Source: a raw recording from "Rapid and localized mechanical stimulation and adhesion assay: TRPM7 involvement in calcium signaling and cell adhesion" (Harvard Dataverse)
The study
The authors vibrate the soft gel beside human umbilical vein endothelial cells (HUVECs) with a glass probe and record intracellular calcium. One series varies the gel coating; the other compares siRNA against the ion channel TRPM7 with non-targeting siRNA.

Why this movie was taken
It is one of many recordings in the siRNA series, here the non-targeting control (siRNA 2 days earlier), on fibronectin-coated 20 kPa polyacrylamide at 37 C. Left: DIC. Right: same field, YPet/ECFP ratio of the Cameleon calcium sensor (higher = more calcium); log colours: blue <=1.5, cyan 2.0, green 2.7, yellow 3.7, red >=5. Brightness follows sensor fluorescence; colour in dim areas is unreliable, and YPet saturation lowers the ratio in the brightest pixels. Widefield, 40x; about 0.4 µm per pixel (inferred). 29 unevenly spaced frames over 0-710 s: every 30 s to 210 s, a pause, then about every 5-11 s from 319 to 380 s, then every 30 s. The stimulus (about 207 Hz, probe about 6 µm from the cell edge) falls in the pause between frames 8 and 9; it is not filmed and the probe position is not logged. No bleach or drift correction.

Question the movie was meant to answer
Does the calcium ratio in control-siRNA cells differ before and after local gel vibration, and if so where and when?

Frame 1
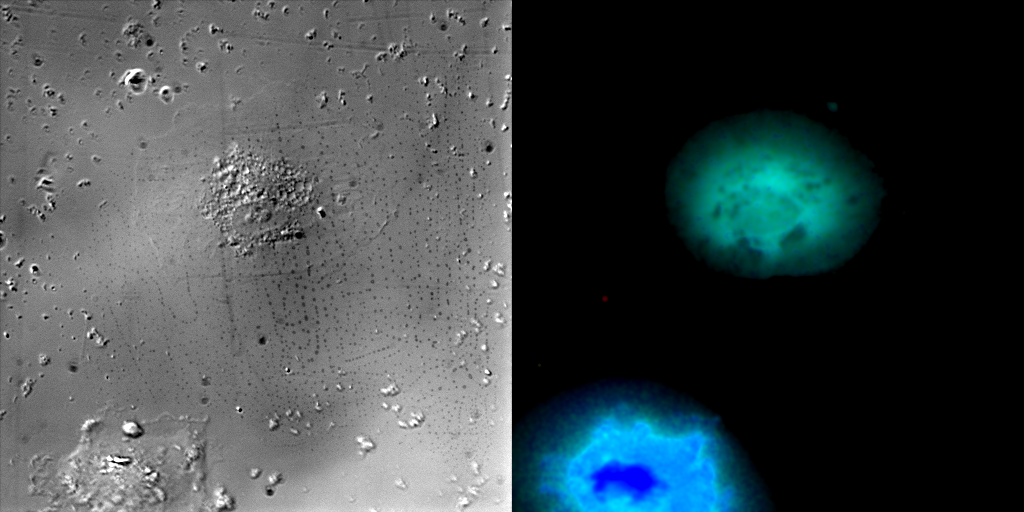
This is an isolated human umbilical vein endothelial cell, adhering through integrins that bind the fibronectin on the gel and connect it to the actin cytoskeleton. In endothelial cells generally, pumps in the plasma membrane and endoplasmic reticulum keep cytosolic calcium near 100 nM. Force on the adhesions or membrane can open channels such as TRPM7 and let calcium in, sometimes amplified by release from stores. The Cameleon reports this because calcium-bound calmodulin wraps its partner peptide and increases energy transfer from ECFP to YPet. Non-targeting siRNA should leave TRPM7 in place, so the coming vibration tests the response with the channel present.

Before stimulation, the cell appears to be at rest. Its ratio is a fairly even 2 or so across nucleus and cytoplasm, with no local hot spot, although one frame cannot exclude slow oscillations. The cell is spread very thin, with granules crowded around an oval nucleus containing nucleoli. Small sensor-free gaps around the nucleus are probably vesicles or other organelles that exclude the cytosolic probe.

A second cell, cut off by the field edge, gives a lower ratio. Its very low centre may reflect YPet saturation where the cell is thick and bright, so it need not mean lower calcium there.

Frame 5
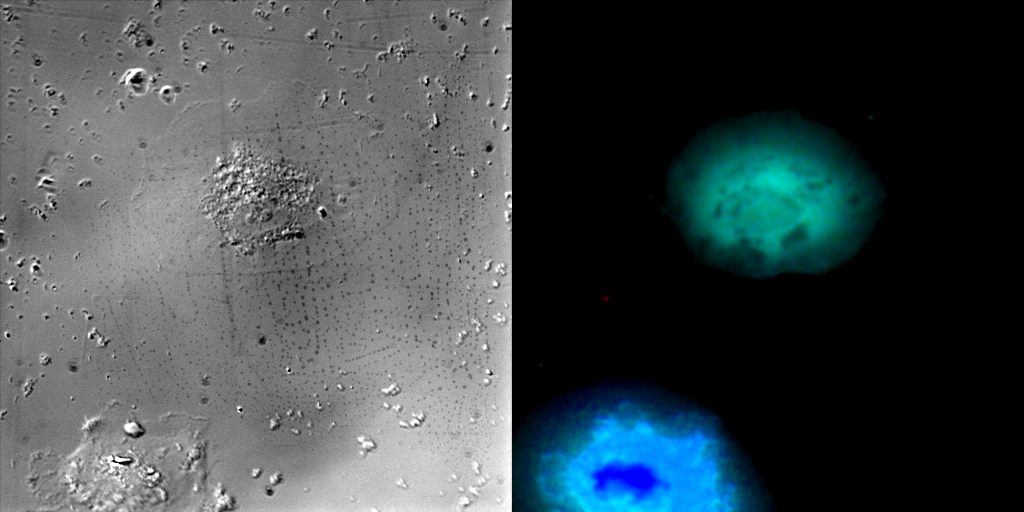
The cell keeps its calcium steady while its edge stays busy. The labels assume even spacing; by the recording schedule these five frames are 30 s apart, reaching 120 s. The Cameleon ratio holds at about 2.1 in nucleus and cytoplasm, with no wave or hot spot, which argues against slow oscillations, though a transient of a few seconds could fall between samples. Calcium entry and leak are probably being matched by pumping, giving a usable baseline.

The thin margin ruffles meanwhile. Faint ridges shift around the periphery, and by the third frame (60 s) one coincides with a small patch of sensor about 7 µm outside the main signal. That patch moves roughly 3 µm toward the cell body in the next 30 s and about 1 µm in the 30 s after, merging with the margin, as expected for a ruffle carried inward by actin retrograde flow. A folded membrane holds more cytosol, so the sensor becomes detectable there; the patch need not mean local calcium entry. It also shows that the cell extends beyond the visible oval of sensor.

The neighbour's edge also remodels, with its ratio still low.

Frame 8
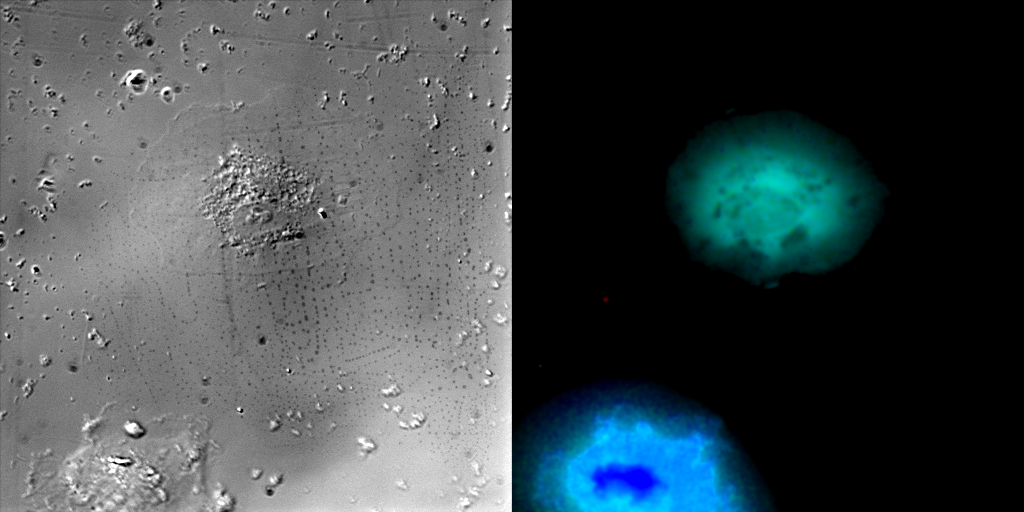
The cell still holds its calcium steady while actin keeps reshaping its thin margin. Through the eighth frame, 210 s by the recording schedule, the Cameleon ratio stays near 2.1 in nucleus and cytoplasm, extending the pre-stimulus baseline and giving no sign that edge movement alone raises calcium throughout the cell.

The ruffling shifts to new sites. The tiny sensor patches seen outside the cell body at 120 s are gone by 150 s, when a faint one appears just beyond the side facing the neighbour. It becomes more compact and distinct by 210 s, matching a short ridge in DIC. Unlike the earlier patch, it slides a little along the edge but stays within about 2–4 µm of the body, so it is probably a fold thickening near its place of origin rather than being swept inward. On the opposite side, the lamella's edge gathers into a sharper ridge with its own trace of sensor. Local actin assembly or failed adhesion could lift such folds; these frames cannot separate them.

The neighbour's fringe also keeps remodelling without a clear ratio change.

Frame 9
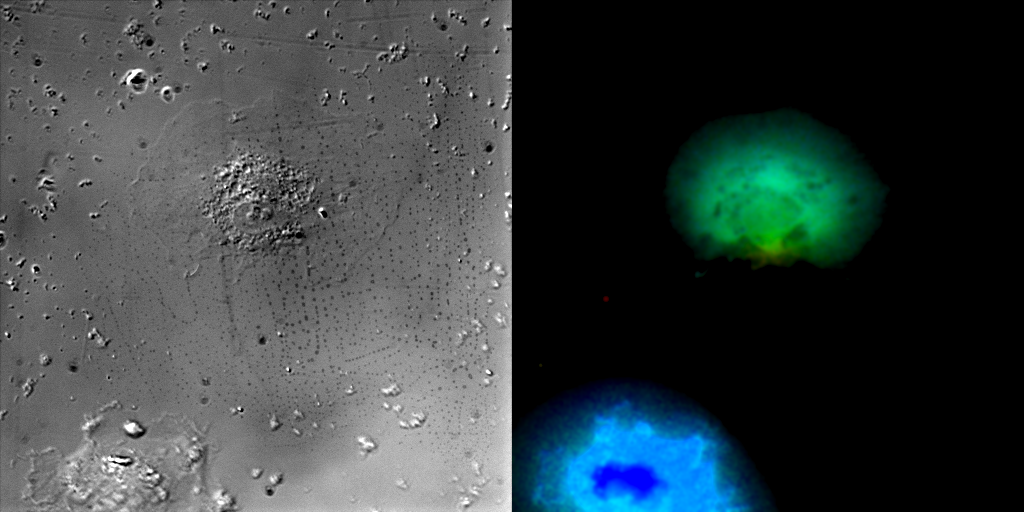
The cell has raised its cytosolic calcium, most strongly on the side facing the neighbour. The label assumes even spacing: this is the ninth frame, about 319 s by the recording schedule, so it is the first after vibration, and the last baseline frame was at 210 s. From a baseline of about 2.1 the Cameleon ratio has reached only 2.2 on the far side, 2.4–2.5 in the nucleus and 3.0–3.3 in a patch between nucleus and near margin. The neighbour does not change, even in its dimmer rim, which argues against a field-wide artefact.

This smooth gradient suggests local entry, perhaps through TRPM7 or other stretch-sensitive channels, followed by diffusion or store release. In earlier HUVEC vibration work the rise was strongest near the probe, and chelating extracellular calcium abolished it in most cells (PMC3203865). The hot side is therefore probably the probe's, though its position is not logged. The onset went unfilmed, and the hot spot borders dim, less reliable pixels.

On the same side, the sensor's boundary has pulled in by about 3–8 µm, while the other margins held, so the cytoplasm there has probably thinned or contracted, possibly through calcium-activated myosin or lost adhesion. A new hooked fold carries a trace of sensor nearby; on the opposite lamella, the earlier fold has flattened.

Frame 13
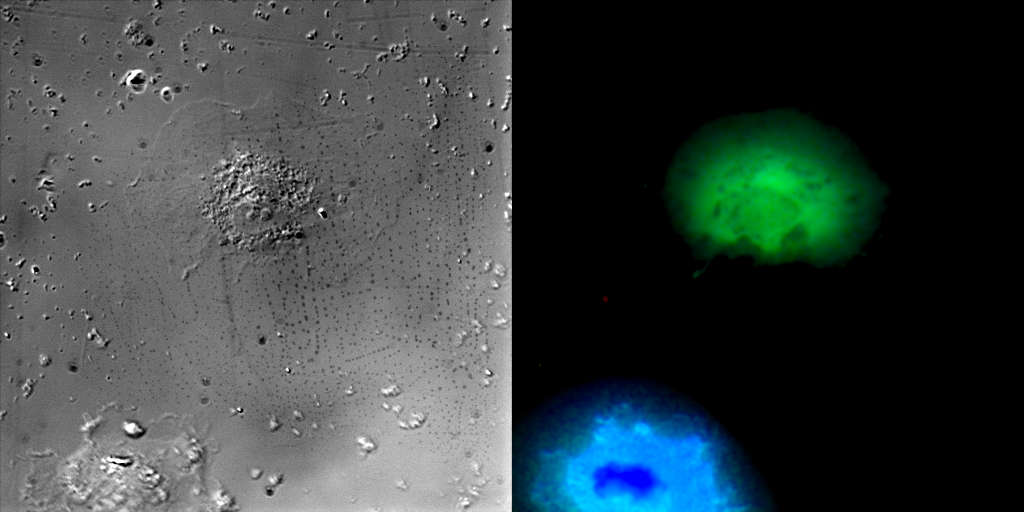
The cell's calcium rise is becoming cell-wide while its local peak subsides. By the recording schedule these frames are only 5–7 s apart, so the interval from 319 to 343 s lasts well under a minute. The cell's median Cameleon ratio rises from about 2.3 to 2.5, by more than half in the first step and then more slowly, reaching its highest filmed value at 337–343 s. The side far from the neighbour catches up from 2.2 to about 2.45. Meanwhile the patch beside the nucleus falls from 3.0–3.3 to about 2.7, losing the most in the first 6 s.

This pattern fits entry that began on the side facing the neighbour, then slackened there as calcium spread. Such a small patch probably could not supply the whole rise. In earlier HUVEC vibration experiments, depleting ER stores or blocking phospholipase C left mostly local responses (PMC3203865), so IP3-triggered release probably helps carry this one across the cell. The neighbour stays low, so the response remains confined to this cell.

The retracted margin draws in slightly more and is scalloped, and a thin strand now joins the hooked fold to the body, like a retraction fibre still anchored to fibronectin.

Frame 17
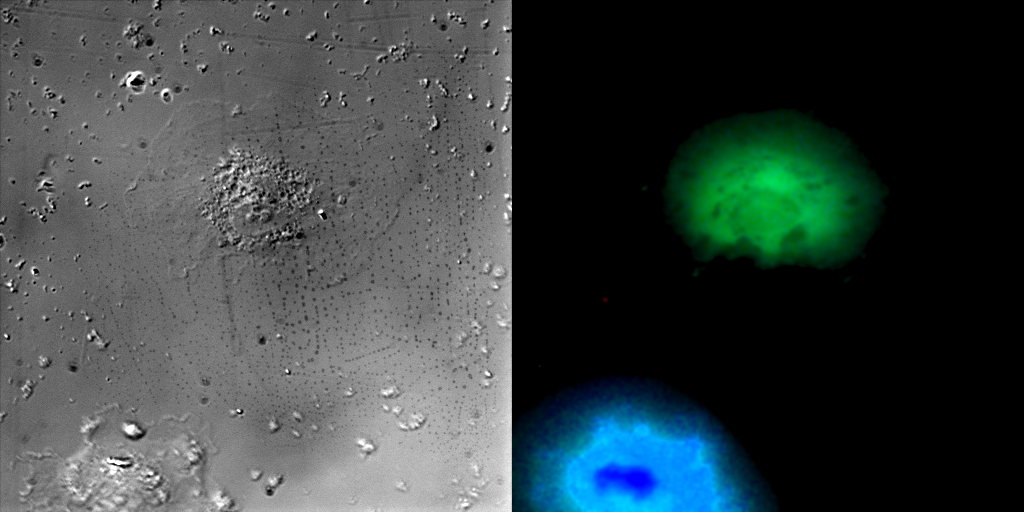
The cell now holds its raised calcium on a plateau that is just starting to fall. By the schedule, these frames cover only about 26 s, from 343 to 369 s. The Cameleon ratio drifts gradually from about 2.52 to 2.47, still well above the baseline of 2.1. The far side of the cell holds near 2.45, so the small decline comes almost entirely from the side that was hottest, which drops until it matches the rest. That supports the earlier reading of local calcium being diluted, buffered or pumped away. A steady level elsewhere suggests that clearance by pumps is still nearly balanced by calcium arriving from the hot side, continuing entry or store leak.

The lamella keeps remodelling while calcium stays high. The ridge on the side far from the neighbour flattens, and tiny sensor patches appear at other sites on the periphery, probably new folds. The strand to the hooked fold thins, and by the last frame its sensor signal is interrupted, so it has either broken or become too thin to detect. The retracted margin has barely respread, and the neighbour's ratio stays low.

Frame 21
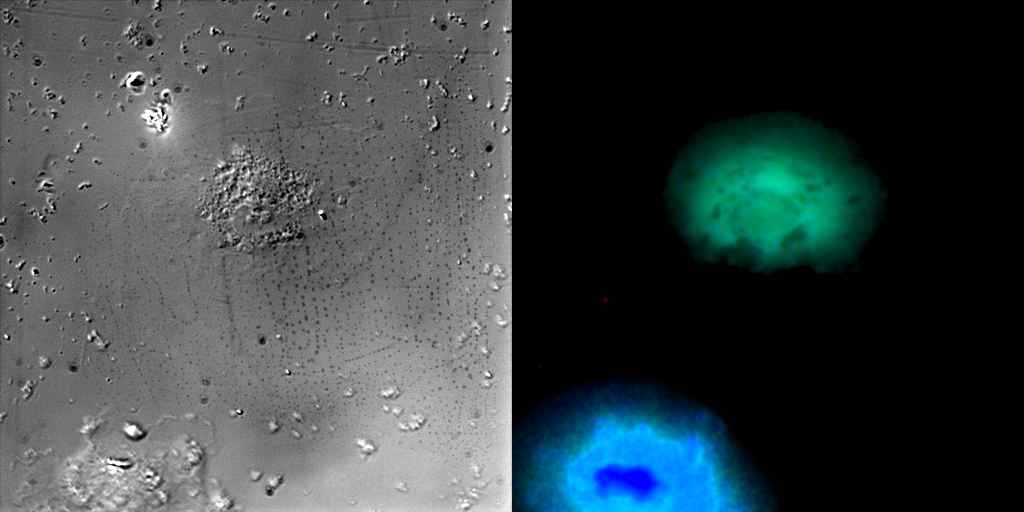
The cell is now clearing its calcium faster than it enters or leaks, so the tentative fall has become a clear recovery. By the recording schedule this interval runs from 369 to 470 s. The Cameleon ratio drops from about 2.47 to 2.20 across cytoplasm and nucleus together, removing some 70% of the rise above the baseline of 2.1. Neither the hot spot nor an oscillation returns. Entry has probably slackened, letting plasma-membrane and ER pumps dominate, although the ratio cannot say which. Bleaching is an unlikely cause, because the baseline was flat and the neighbour's ratio is steady here.

The retracted side begins to respread as calcium falls: thin sensor-bearing cytoplasm refills the shallower bays and regains roughly half of the lost area by 470 s, mostly after 410 s, though the margin stays scalloped. Relaxing contraction and renewed actin protrusion could both contribute. Elsewhere folds sharpen along the lamella, then flatten, and the sensor patch at the hooked fold disappears. A refractile clump that abruptly appears over the lamella carries no sensor and is probably settled debris; calcium keeps falling through its arrival.

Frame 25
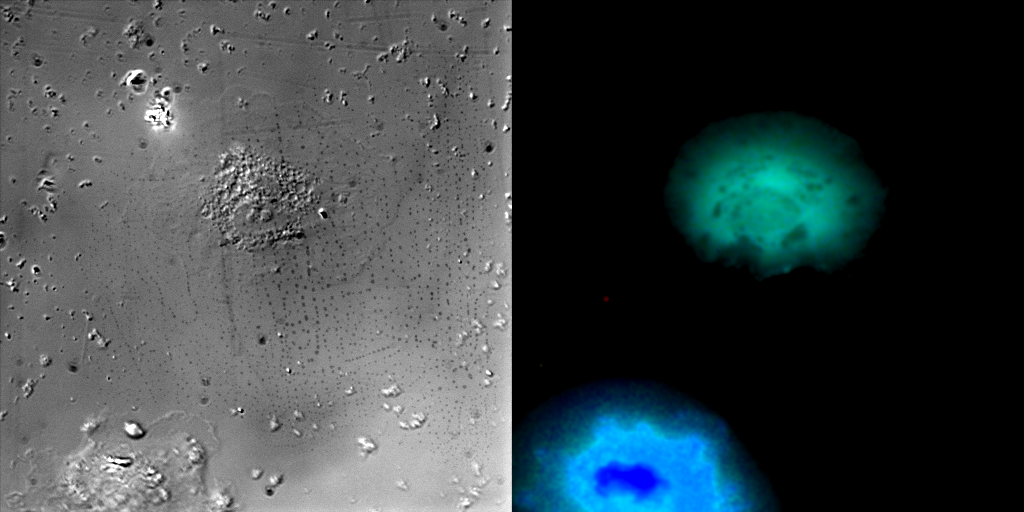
The cell has nearly finished returning its calcium to the resting level. By the recording schedule this interval runs from about 470 to 590 s. The Cameleon ratio eases from about 2.20 to 2.11, just above the baseline of 2.09, with no new peak or hot spot. The fall is slower in absolute terms, but it continues the same roughly exponential recovery, with the excess halving about every 50 s, as expected when pumps have less excess calcium to remove and clearance comes back into balance with leak. Nucleus and cytoplasm fall together, so calcium equilibrates between them faster than it is cleared. The neighbour's ratio stays steady.

The retracted side keeps remodelling as calcium recovers, but its regained area does not grow further. Small sensor-bearing projections extend and withdraw along the scalloped margin, and by the last frame one stretch carries a sharper fold. This supports renewed protrusion there, probably by local actin assembly, but the deeper bays remain. On the far side, the lamella raises a thin arched ridge without a matching calcium change.

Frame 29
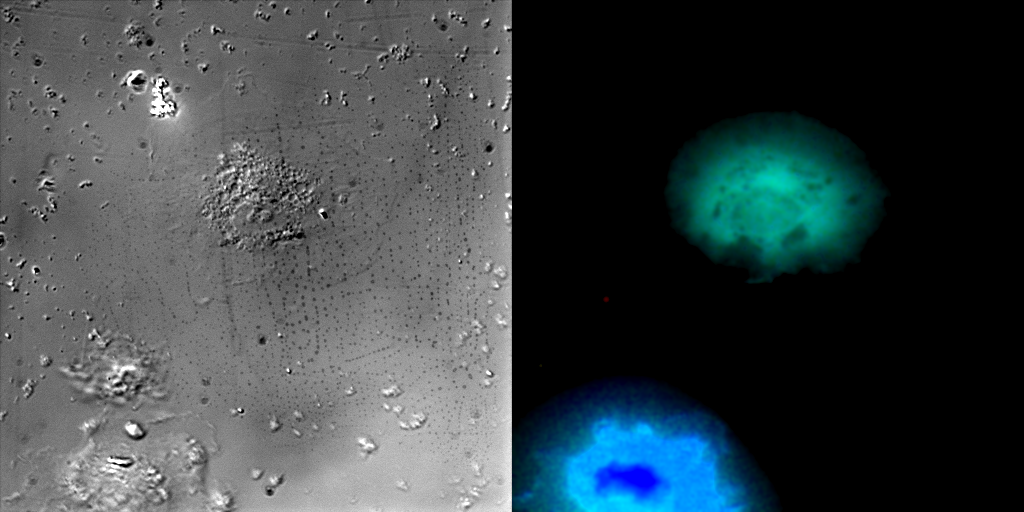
The cell has brought its calcium back to about its pre-stimulus level. By the schedule these frames span about 590 to 710 s. The Cameleon ratio has levelled at about 2.11 in cytoplasm and nucleus, within about 0.03 of baseline, with no rebound or oscillation, so pumping probably balances entry and leak again. The small remainder is no longer falling; it could be a slightly raised resting level or drift in the sensor.

The retracted margin is still repairing itself: at one stretch a sensor-bearing fold extends as far as the pre-stimulus edge or slightly beyond it, but bays remain and about a third of the lost area is still missing. Shape therefore recovers less completely than calcium, probably because actin and adhesions must be rebuilt.

A large sensor-free body, probably a detached cell or debris, drifts in over the neighbour and settles beside it without changing either cell's ratio.

Overall, calcium in this control cell rose across the unfilmed vibration, strongest on one side, became even within about half a minute of filming, and cleared over roughly four minutes. Whether TRPM7 carried the entry needs the knockdown comparison.

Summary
Pumps normally hold an endothelial cell's cytosolic calcium low, while integrins and actin transmit force from the gel to channels that can admit calcium. During the baseline (0–210 s), this cell kept its Cameleon ratio near 2.1 while its thin margin ruffled. Labels assume even spacing, so the times here follow the recording schedule. By the first frame after vibration, about 319 s, the ratio graded from 2.2 on the far side to 2.4–2.5 in the nucleus, with a patch of 3.0–3.3 between the nucleus and the margin facing the neighbour. That margin had also retracted by about 3–8 µm. By about 340 s the rise was cell-wide, near 2.5, while the patch faded, as expected if calcium spread from one side, with stores probably contributing. A brief plateau then gave way to clearance, the excess halving about every 50 s: 2.20 at 470 s and 2.11 from 590 to 710 s. The neighbour's ratio stayed low throughout, and the retracted margin only partly respread.

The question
Yes: the calcium ratio differs before and after vibration in this control cell. Frames 1–8 (0–210 s) are flat near 2.1. Frame 9 (label 203 s, about 319 s) is raised throughout, most on the side facing the neighbour. Frames 10–13 (to label 304 s, about 343 s) show the far side catching up; it is even by frames 15–17 (355–369 s), and frames 18–29 show the return to near baseline.

The movie answers only partly. Onset and perhaps the true peak fall in a gap of about 109 s, so delay and starting point are unknown. The probe position is not logged, but the hot side is probably its side: in three other control recordings and two TRPM7-siRNA recordings, the edge on this same side of the field also brightens across the pause, and the group's earlier study placed the probe below the cell (PMC3203865). One cell without a sham cannot establish causation or TRPM7's role; one TRPM7-siRNA cell showed a strong local rise even before vibration.

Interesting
The side with the highest calcium is also the side that retracted. Calcium-activated myosin could have pulled it in, or vibration could have detached it first. The coincidence is clear; the cause is uncertain. Filming through the stimulus with BAPTA, or with a non-fluorescent blebbistatin derivative (PMC4886532) since ordinary blebbistatin disturbs this sensor's channels (PMC3203865), would help separate these.

The hot patch lost the most in 6 s, then lingered for another 20–30 s. That tail could mean continued local entry, but buffers slow calcium diffusion (PMC4335178), so slow spreading across a cell this wide may be enough. A small membrane tear that resealed is an alternative to channels; cultured endothelial cells reseal wounds using entering calcium (PMC9527316). The retained sensor signal argues against a large leak. Confidence is low, because dim cytoplasm may distort the ratio. A membrane-impermeant dye and channel blockers would test this; calcium-free medium would stop entry by either route.

Shape recovered less completely than calcium. The margin regained about half of its lost area while calcium fell, mostly between 410 and 470 s, then stalled; bays remained at 710 s although the ratio was nearly at rest. Adhesion and actin rebuilding may set the later pace, or lasting RhoA activity may resist spreading. I am fairly confident of the delay, not its mechanism. Paxillin and LifeAct imaging, with ROCK inhibition after retraction, would test it.

